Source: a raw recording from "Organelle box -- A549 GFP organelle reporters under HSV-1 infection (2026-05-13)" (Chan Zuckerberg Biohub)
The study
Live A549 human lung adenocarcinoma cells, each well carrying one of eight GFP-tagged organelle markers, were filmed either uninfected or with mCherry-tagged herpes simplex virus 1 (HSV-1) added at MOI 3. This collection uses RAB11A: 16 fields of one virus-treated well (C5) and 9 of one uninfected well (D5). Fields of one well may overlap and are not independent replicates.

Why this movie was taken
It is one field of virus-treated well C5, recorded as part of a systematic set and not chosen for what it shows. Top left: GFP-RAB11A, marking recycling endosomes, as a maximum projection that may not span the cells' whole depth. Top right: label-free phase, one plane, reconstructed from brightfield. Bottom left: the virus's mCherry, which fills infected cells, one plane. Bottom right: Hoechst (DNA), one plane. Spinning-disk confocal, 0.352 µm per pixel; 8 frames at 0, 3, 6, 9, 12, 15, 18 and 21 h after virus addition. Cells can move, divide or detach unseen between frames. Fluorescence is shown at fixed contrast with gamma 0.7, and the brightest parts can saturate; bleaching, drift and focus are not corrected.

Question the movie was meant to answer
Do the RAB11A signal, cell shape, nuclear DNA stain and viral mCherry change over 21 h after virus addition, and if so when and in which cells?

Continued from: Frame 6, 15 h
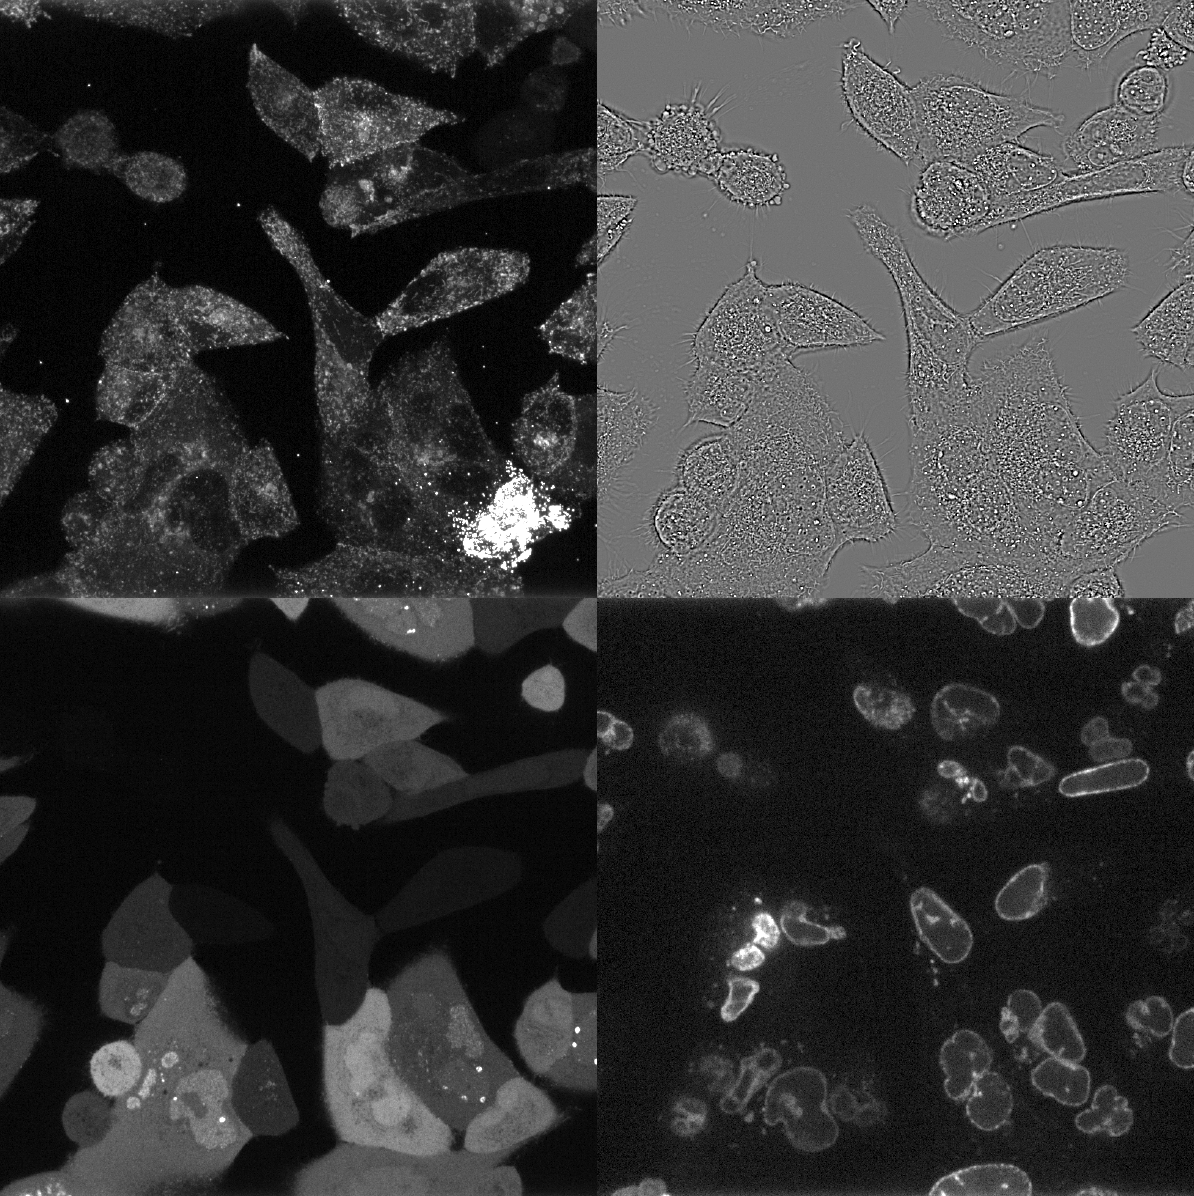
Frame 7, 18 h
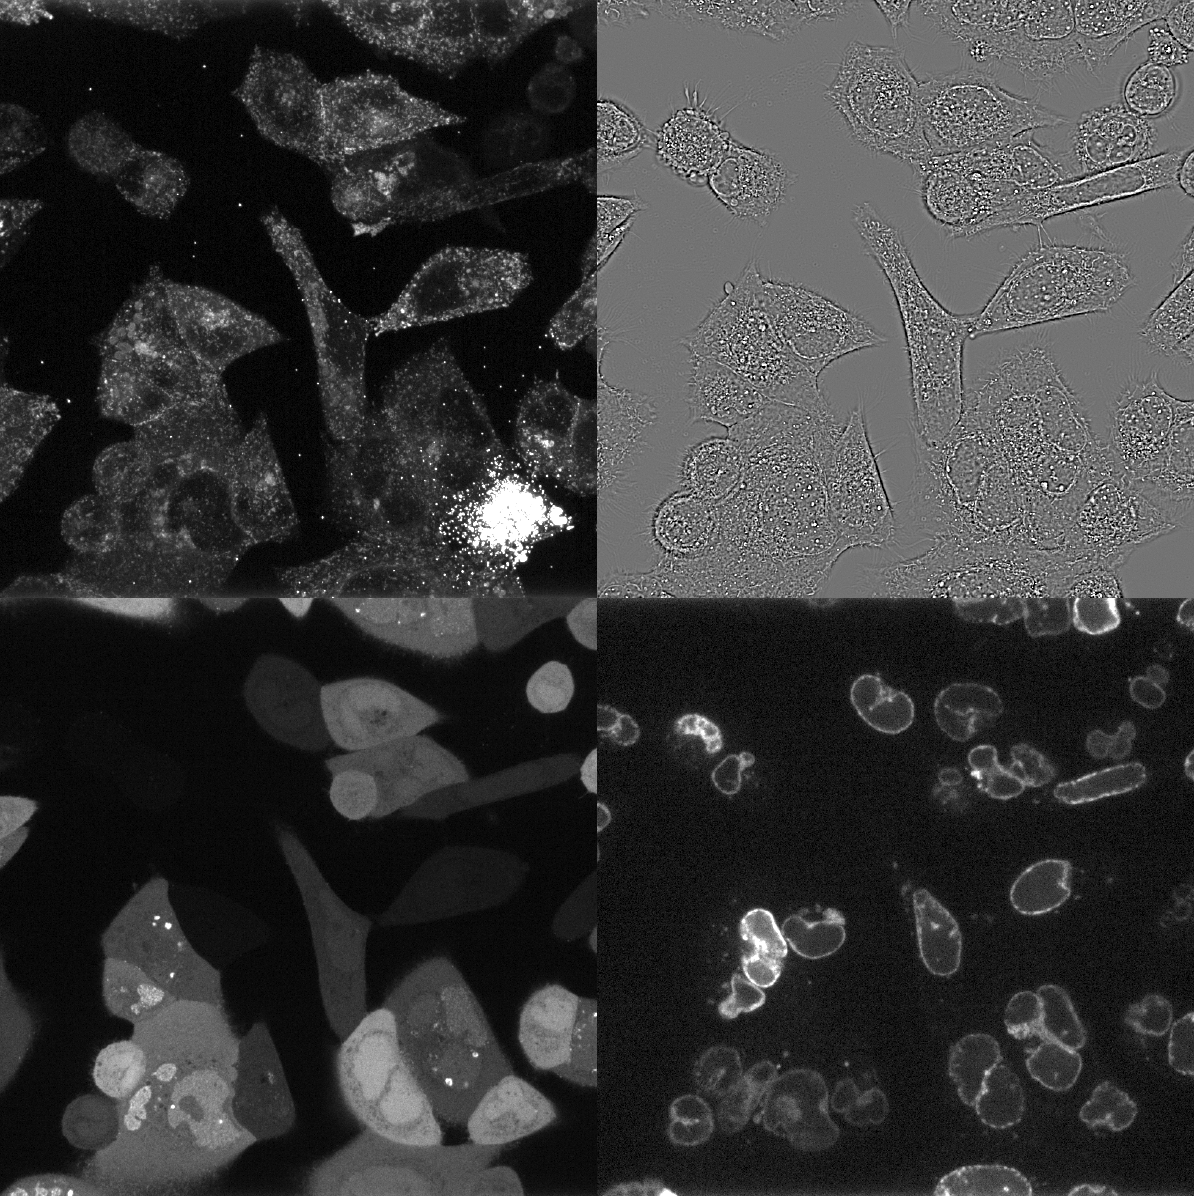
Infection is maturing in cells already reporting it, with more cells still catching up. mCherry rises in the central branched cell, the middle upper cells and the rounded cell overlapping them, but the neighbouring elongated cell stays dim. In the lower bright cell mCherry remains modestly stronger over its nuclei than in the cytoplasm as its body narrows, so reporter or its fusion protein continues to concentrate there. Bright mCherry foci have now spread from the lower to the upper mid-left cell, and two cells beside the large lower-left one have rounded up.

The upper-left spindle cell has broadened and its textured nucleus now shows a rim around a dim interior, consistent with chromatin displacement, though focus may contribute. The nearby rounded pair carries a trace of mCherry: one nucleus is a bright, vacuolated crescent, the other rimmed and budded, and its cell has partly re-spread. Delayed or weakly reporting infection fits best.

The bright mid-left nucleus again forms a joined, rimmed body, favouring lobulation over the fragmentation considered at 15 h.

RAB11A bodies in the lower-right cell now form a dense mass with scattered puncta around it. Compact RAB11A clusters also become about twice as frequent elsewhere since 15 h, beside nuclei in mid-left, right-hand and middle upper cells, while the large lower-left cell keeps only a looser juxtanuclear patch. A milder, common gathering of recycling membrane is therefore emerging.

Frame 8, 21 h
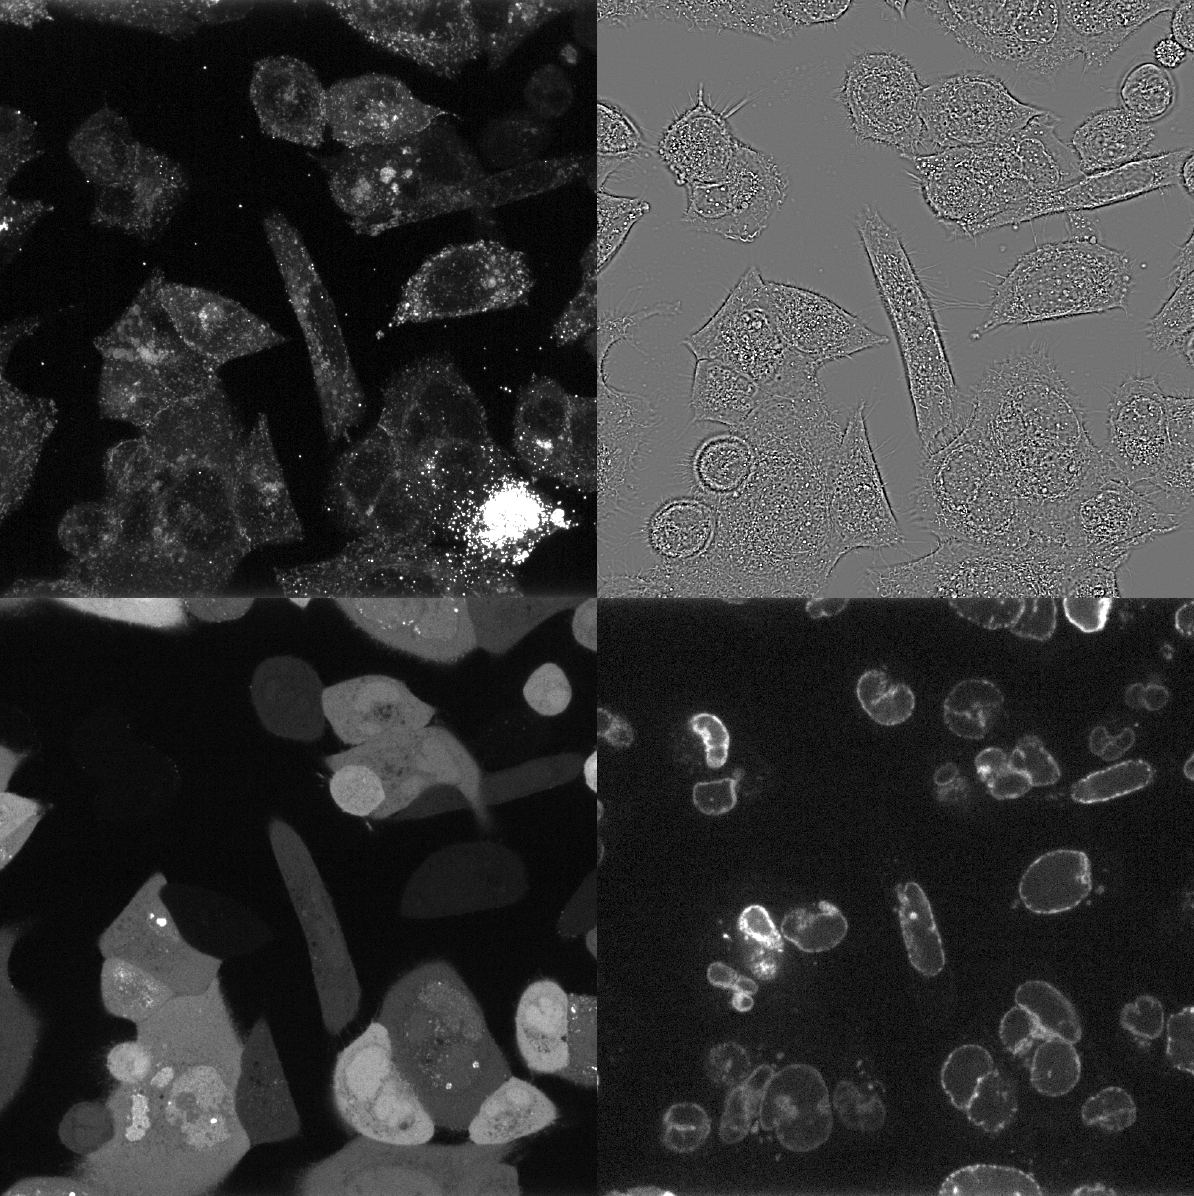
Infection is consolidating at different stages in different cells. The area of mCherry-positive cells barely grows and the earliest, brightest cells have levelled off, while late cells are still filling: the rounded middle upper cell, its neighbour, the mid-left cells and a right-hand cell gain roughly a third to two-thirds more reporter. The upper-left pair stays at trace level, yet spreads further with long retraction fibres, and both nuclei now show clearer Hoechst rims, so delayed or weakly reporting infection is likely there.

Contacts are still being remodelled: the central branched cell has withdrawn its side arm and become a spindle, and its elongated neighbour has pulled in the opposing tip. Loss of adhesion or cortical contraction could explain both. The elongated cell's rimmed nucleus has doubled in cross-section since 9 h, from about 245 to 515 µm², although its reporter is still dim; replication compartments are known to swell the nucleus as they displace chromatin (PMC5473834). No followed cell visibly lyses.

Mid-left mCherry patches have broken into finer granules, perhaps as nuclear compartments reorganise or shift in focus. The bright nucleus there again appears as separate bodies beside smaller ones, so my 18 h preference for lobulation was too strong; fragmentation remains open.

The lower-right RAB11A mass persists, as do the rounder bodies in the middle upper cell and the compact patch in a right-hand cell. Clustering is thus shared by several infected cells but remains far from uniform.

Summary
A549 cells use RAB11A recycling endosomes to return cargo to the plasma membrane, while HSV-1 expresses genes and replicates in the nucleus. At 0 h the sheet was nearly confluent and cycling, with scattered RAB11A puncta and textured interphase chromatin; one metaphase cell had probably divided by 3 h, and no later mitosis was seen. Cells then retracted, cover falling from about 93% at 3 h to 78% at 6 h and 56% at 9 h, whereas uninfected cells spread, closed their gaps and kept dividing. Viral mCherry was barely detectable in a few cells at 6 h, clear in a subset at 9 h and in most of the field by 15 h; at 21 h early cells had levelled off while late ones still rose. By 12 h most nuclei showed a Hoechst rim around a dim interior, probably because replication compartments displaced chromatin. Several retracted cells spread again, and no followed cell visibly lysed. RAB11A accumulated massively in one lower-right cell from 9 h, and compact clusters became commoner elsewhere from 15 to 18 h.

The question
Yes for all four. mCherry is absent at 0 and 3 h, faint at 6 h, strong in early cells at 12 h and widespread at 15 h; a rounded upper-left pair carries only a trace from 15 h. Hoechst changes from textured to rimmed, suspected at 6 h and widespread by 12 h, including cells with little reporter; two uninfected fields show no such change. Shape changes by 6 h, before most cells report. RAB11A changes strongly in one cell (9–21 h), while clusters elsewhere roughly triple by 21 h, as they rise in two sister fields but not in uninfected ones. Mean RAB11A signal in the other cells falls about 40%, against 23–28% in uninfected cells, so bleaching may explain only part. Infection is thus the probable cause of the nuclear, shape and clustering changes, with one well per condition as the main limit.

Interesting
1. Chromatin rims and the first trace of mCherry arose in the same 9–12 h interval in the central branched cell and its elongated neighbour. Yet the elongated cell's nucleus later doubled in cross-section while its reporter stayed far below the brightest cells. Nuclear remodelling may therefore report infection more evenly than this reporter. Moderately sure; focus matters. Test with ICP4 and ICP8 staining, frequent z-stacks and a viral polymerase inhibitor.

2. One lower-right cell built RAB11A into bright bodies and a dense mass around its lobed nucleus, while equally positive neighbours did not. Its signal reached at least 2.5 times its 6 h level, so clustering alone cannot explain it; blocked turnover, virus-associated membrane gathering or aggregation of the tagged protein could. HSV-1 is known to take its envelope from recycling endocytic membranes in a Rab11-dependent process (PMC8262985). RAB11A-bright particles also appeared in cell-free gaps from 15 h, perhaps shed membrane. Test with transferrin recycling, capsid and lysosome markers, endogenous RAB11A staining and correlative electron microscopy.

3. Reporter timing varied by about 9 h between neighbours. Several broad cells reported early, but so did two small rounded ones, while several retracted cells reported late and re-spread as mCherry rose. Virus dose or cell state may set the delay; a few cells make this tentative. Test by tracking many infected and uninfected cells, measuring area, cell-cycle stage and incoming genomes.

